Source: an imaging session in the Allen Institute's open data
# A few flashing spots change which cells are active in deep visual cortex

Half a millimetre below the surface of this mouse's primary visual cortex, a small set of excitatory neurons fired steadily while their part of the screen was plain grey. Then about six small spots at a time began to flash across the screen, leaving 95% of it grey. Within seconds most of those busy cells fell quiet, and a larger set that had been nearly silent took over. When the spots gave way to a blank screen, the first set came back.

The flashes had a second effect. While the mouse sat still, pooled activity across the imaged volume swung up and down, collapsing to its blank-screen level every few seconds at moments that the pictures did little to predict. As activity fell, the tissue followed the beat of the flashes more strongly, while single cells reported less about where the spots were. Running largely removed these collapses.

## The circuit and the experiment

The cells lay 434 to 514 micrometres deep, probably in upper layer 5 and perhaps at the bottom of layer 4. Other work shows that layer 5 pyramidal cells gather input from the layers above and from the thalamus, and send the result to other cortical areas and to subcortical targets. Many fire without any stimulus, so vision can move their output down as well as up.

The mouse, an adult female from the Allen Institute's V1 Deep Dive project, made the calcium indicator GCaMP6s in its excitatory neurons. A two-photon microscope imaged six planes, six times a second, for an hour. The sample is 151 cells, each counted once even if it appeared in several planes, and 127 come from the upper three planes. An "event" here is a clear calcium transient, probably a burst of spikes. "Neuropil" is the glow of the dendrites and axons between cell bodies, a rough measure of pooled activity that may include light from shallower tissue.

The mouse had no task, and ran for 11% of the time. It saw drifting gratings, either filling the screen or confined to a patch, a 30-second film shown 30 times, and five minutes of grey. It also saw two kinds of flashed stimulus, each changing about three times a second: natural photographs, and scattered black and white squares about 9 degrees wide, called spots here. The single grey period came straight after the first block of spots.

The cells had the usual visual properties. Full-screen gratings revealed tuning in 69 of them (46%). The spots revealed a receptive field, the small region where a stimulus drives a cell, in 36%. The film engaged nearly all, with 146 cells repeating their response better than chance.

## Spots replace the active population

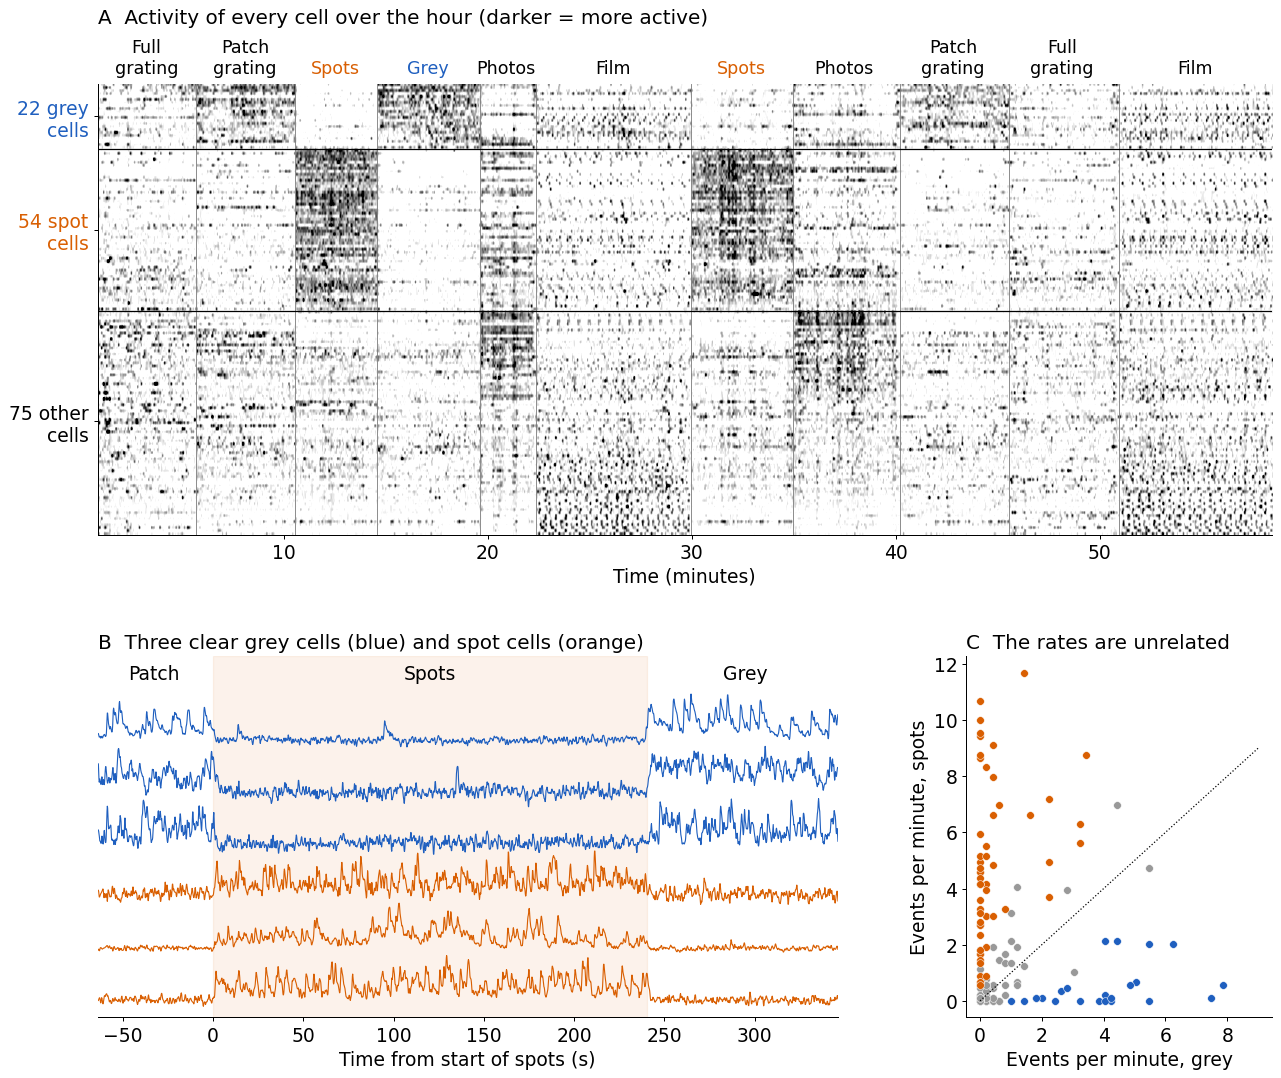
Twenty-two cells (15%) were consistently less active in both blocks of spots than on grey. These "grey cells" dropped from 4.0 to 0.5 events per minute, and eight of them produced no event in nine minutes of spots. Another 54 cells (36%), the "spot cells", rose from 0.5 to 4.8 events per minute. Grey cells supplied 58% of all events on grey and 4% during spots. The whole population doubled its rate, from 1.0 to 2.1 events per minute, so its average gave no hint that many of the busiest cells had been switched off.

The drop was more than an accident of picking extreme cells. The 15 most active cells in one half of the grey period produced 5.0 events per minute in the other half, and only 1.6 during spots. Grey cells also fell, from 2.9 to 0.3, when the mouse was still in both conditions. Both groups kept nearly the same members under weaker or stronger correction for neuropil glow, and 13 grey cells qualified with no correction at all.

Each stimulus had its own stable roster. Across cells, the rates in two blocks of spots 19 minutes apart correlated at 0.91, whereas rates on grey and during spots correlated at −0.02. That means the rosters were independent, which is different from being mutually exclusive: 13 cells exceeded two events per minute in both conditions, close to the 10 expected by chance. Grey cells and spot cells were intermingled in the tissue, and the names describe behaviour without implying two cell types.

The likely mechanism is shared inhibition. In other work, active pyramidal cells recruit interneurons that inhibit their neighbours broadly. A cell with strong input from the spots would overcome that inhibition, while a cell without it would lose the firing it had. Consistent with this, 40 of the 54 spot cells had a mappable receptive field, against 3 of the 22 grey cells, although a silenced cell is hard to map. No interneurons were recorded, so a withdrawal of excitation remains possible.

## Suppression lifts quickly, and a distant patch causes little of it

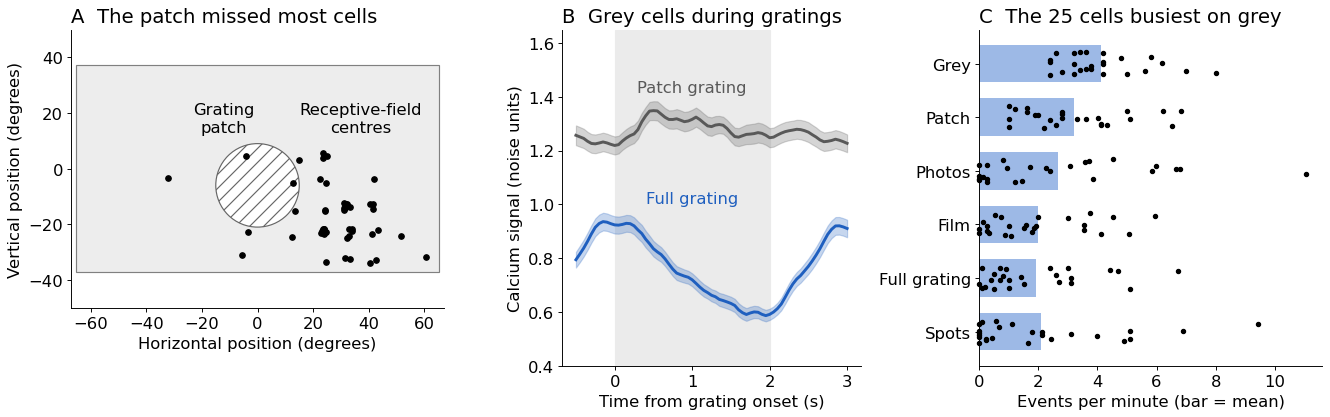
The grating patch missed most of these cells. Assuming the standard screen layout, receptive fields lay a median of about 34 degrees from the centre of a patch roughly 30 degrees across, and only two were centred inside it. Just 5 cells showed tuning to the patch, against 69 for the full screen. That difference says little about preferred size, but it shows what a small, strong stimulus elsewhere in the visual field does to these cells.

It did little, although it brightened the neuropil nearly as much as a full-screen grating did (1.4% against 1.7%). Grey cells carried on at 3.1 events per minute, and the roster in the two patch blocks resembled the roster on grey, with correlations of 0.71 and 0.81. Full-screen gratings held grey cells to 1.6 events per minute. Eleven of the 22 declined reliably during each two-second full-screen grating, compared with two during the patch. Their signal began to climb again about 0.2 to 0.3 seconds after the grating vanished. This stimulus-locked release argues against slow drift or general arousal as the cause. The pupil was also about the same size in the first patch block, when grey cells fired, as in the spot block that followed, when they did not.

Suppression was not peculiar to spots. The 25 cells busiest on grey fell from 4.1 events per minute to 2.1 during spots, 2.0 during the film, 1.9 during full-screen gratings and 2.7 during photographs, against 3.2 with the patch (panel C). Spots covering 5% of the screen thus did about as much as pictures that filled it. Sometimes the 28-degree region at the centre of the receptive fields stayed empty of spots for a second and a half or more, yet grey cells hardly recovered and spot cells stayed active. Both effects therefore either gather over a wider region or outlast each flash.

## Activity on grey is sparse and nearly independent between cells

The median cell produced 1.3 events per minute over the hour, with most cells between 0.4 and 2.9. A typical event lasted 1.6 seconds at half height, and the largest 1% were at least three times the median size. At any moment about 4% of cells were clearly active on grey, 5% during the film and 9% during spots.

On grey, the work was very unevenly shared. A tenth of the cells produced half the events, and 63 cells produced none in five minutes. These silent cells could respond, since 61 of them followed the film. In cells active under both conditions, events on grey were 90% as large as events during the film. Vision mainly changed which cells had events and when.

The 39 cells that fired more than once a minute on grey did so almost independently, with an average pairwise correlation of 0.03 once running, pupil size and neuropil were discounted. The weak pattern among these pairs was real, because it recurred during the distant patch (correlation 0.49). It partly matched their shared trial-to-trial fluctuations during the film (0.20). But it barely matched the similarity of their average film responses (0.06, within the range of chance).

Cells that liked the same moments of the film thus showed little tendency to fire together in its absence. Their spontaneous firing probably reflects each cell's own excitability plus a little shared non-visual input. The grey period came before this session's first showing of the film, so it is no test of replay.

## During flashes, resting activity swells and collapses every few seconds

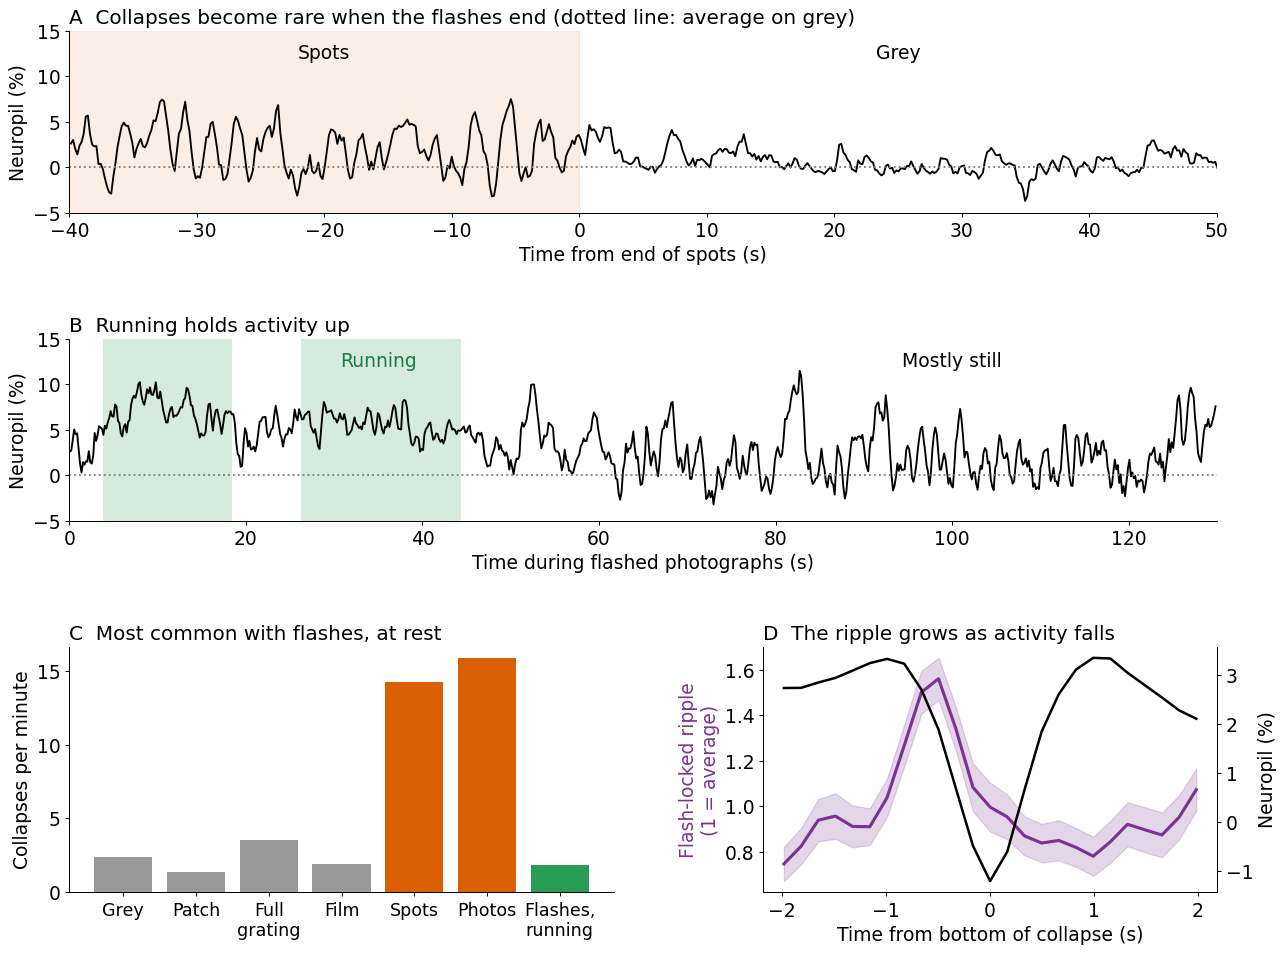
During spots and photographs, the neuropil of the resting mouse rose and then repeatedly gave way. These collapses, dips of at least 3% in its brightness, came 15 times a minute, against 2.3 during gratings and the film. They appeared in all four flashed blocks, at 12 to 18 per minute. Each lasted about 1.1 seconds, and they were irregularly spaced, typically 2.4 to 6.8 seconds apart. They were the troughs of a continuous swing, with peaks just as frequent, that typically ran from 4% above the average on grey to 1% below it. Overall, fluctuations on this timescale were 2.5 times as large as on grey.

The whole volume moved together. Opposite corners of the field correlated at 0.78, as did the top and bottom planes. Cell bodies took part, though less deeply than the neuropil. Of the 54 spot cells, 51 followed the fluctuation even with the surrounding glow fully subtracted, and in a collapse they lost about a quarter of the signal that the spots had added. Grey cells did not step into the gaps.

The pictures explained little of the timing. When twelve photographs cycled 40 times in fixed order, only 5 to 7% of the fluctuation repeated with the cycle. A longer photograph sequence reproduced 18%, and one short repeated stretch of spots about 29%. Wheel movements, pupil size, eye movements and the eyelid together predicted about a fifth. A twitch of the wheel was followed by a 3% rise, against under 1% on grey or with the patch. Yet the fluctuations were nearly as large when wheel and eye were motionless, which argues against brain movement. Whisking was not measured and could account for more.

Running cut the collapses to 1.9 per minute, even though it raised the level from which activity could fall. Shallower dips persisted during running, at about half their resting rate. The flashes seem to set up an unstable condition, and the animal's state then decides whether it gives way.

## Falling activity follows the beat but carries less of the picture

Each flash left a small ripple in the neuropil, peaking about 0.2 seconds after the picture changed. If a collapse simply meant that visual input had been shut off, by a closing eyelid for instance, the ripple should shrink. It grew instead. The ripple was 1.8 times as large while activity was falling as while it was rising (95% interval 1.5 to 2.1). The difference had the same sign in all four blocks and peaked about half a second before the bottom of a collapse. Running, which raised overall activity, reduced the ripple by 30%.

Single cells went the other way. A cell's extra response to a spot inside its own receptive field was 38% smaller during falling activity than during rising activity, and 44 of the 54 mapped cells showed a loss. Some loss is expected whenever activity is declining. The surprise is that the tissue became more tightly locked to the flashes at the same time.

A known rhythm could explain this. Visual stimuli can trigger bouts of 3 to 5 Hz oscillation in awake mouse visual cortex that make neurons less responsive (Einstein and colleagues, 2017), and the rhythm has been tied to the loop between thalamus and cortex (Nestvogel and McCormick, 2022). Voltage imaging found that evoked bouts, near 5 Hz, last about 0.7 seconds, and that spontaneous ones occur about 1.5 times a minute on a blank screen (White and colleagues, 2026). The flashes here arrived at 3.2 Hz, at the low end of the band.

My guess is that they repeatedly pull the resting loop into this rhythm. Cells would then fire briefly in step and be held down in between, giving a stronger beat, less total calcium and weaker selective responses. Imaging at six frames a second cannot resolve such an oscillation directly. Some GCaMP mouse lines also have epileptiform discharges (Steinmetz and colleagues, 2017). Those appear as large, brief surges, unlike these slower swings, but only electrical recording could settle either question.

## Running amplifies what the stimulus is already driving

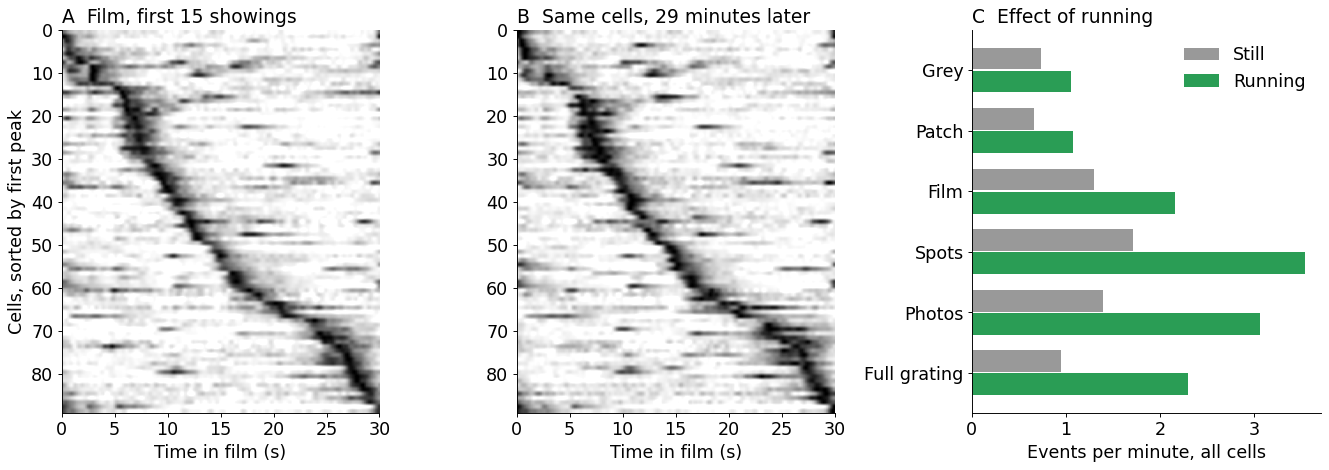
Running raised event rates 2.1-fold during spots, 2.2-fold during photographs, 1.7-fold during the film and, in only half a minute of running, 2.4-fold during full-screen gratings (panel C). On grey and with the distant patch, the rise was a smaller 1.4- and 1.6-fold. The neuropil drew a sharper line. It brightened by nearly 5% when the mouse ran during flashes, and did not measurably change when it ran on grey or with the patch. The pupil widened by about 30% in each of these cases, so similar arousal had very different consequences.

Which cells gained depended on the screen. During spots, 48 of the 54 spot cells rose with running; on grey, only 20 did. A cell's running effect on grey predicted its effect during the distant patch (correlation 0.65) and partly during the film (0.4), but hardly at all during spots (0.12) or photographs (0.03). During the film, running scaled cells' responses at their preferred moments by a median of 1.4. Running did not undo the change of roster: grey cells in the running mouse produced 1.2 events per minute during spots, against 4.2 on grey.

In upper layers, running likewise boosts excitatory cells during visual stimulation and has little effect on them in darkness (Pakan and colleagues, 2016). Here it probably raises the gain on existing input, through neuromodulators or the thalamus. This session cannot separate locomotion from the arousal that comes with it.

## The onset fades in seconds, but selective responses last the hour

Each flashed block opened with a surge of 11 to 17% in the neuropil, of which only 21 to 58% remained 5 to 15 seconds later. The mouse moved at three of these onsets. At the fourth it was motionless, and the surge still lost nearly two thirds of its height within five seconds. Depressing synapses and growing inhibition are the usual explanations for such fast adaptation. After that, little wore off. Spot cells lost only 11 to 14% of their added signal across a block, and their rates in the two blocks were 4.9 and 4.8 events per minute.

The film drew out a sequence (panels A and B above). Each of the 89 most reliable cells, those whose single showings correlated above 0.2, stayed above half its peak for a median of 3.3 of the 30 seconds. Twenty-nine minutes later the sequence was essentially unchanged. Response shapes correlated at 0.93 between early and late blocks, against 0.94 between interleaved showings, and late responses at rest were 1.03 times the early ones. Patterns from one block identified which second of the film was playing in a single showing of the other 82% of the time, compared with 83% within a block and 3% by chance. This held although the eye was about a third less open in the late block.

Not everything was constant. Resting event rates fell by 26% between the early and late full-screen grating blocks and by 42% between the patch blocks, against 7% for film and spots. Yet tuned cells answered their preferred grating nearly as strongly as before. Background firing seems to have waned while well-driven responses held. The cause is unclear: the eye was much narrower in the late full-screen block but not the late patch block, and the resting pupil showed little sign of drowsiness.

## What this suggests

In this one mouse, the deep excitatory cells kept a stable visual code, while the set of cells that was active could change within seconds. The cells that dominated the blank screen were not a baseline on which vision was added, because every screen-wide stimulus turned many of them down. Rapid flashes, often treated as a neutral way to map receptive fields, also pushed the resting circuit into swings rarely seen with the film. The sample favours bright, active cells, and their projection targets are unknown. Whether grey cells and spot cells send their output to different places is the obvious next question.

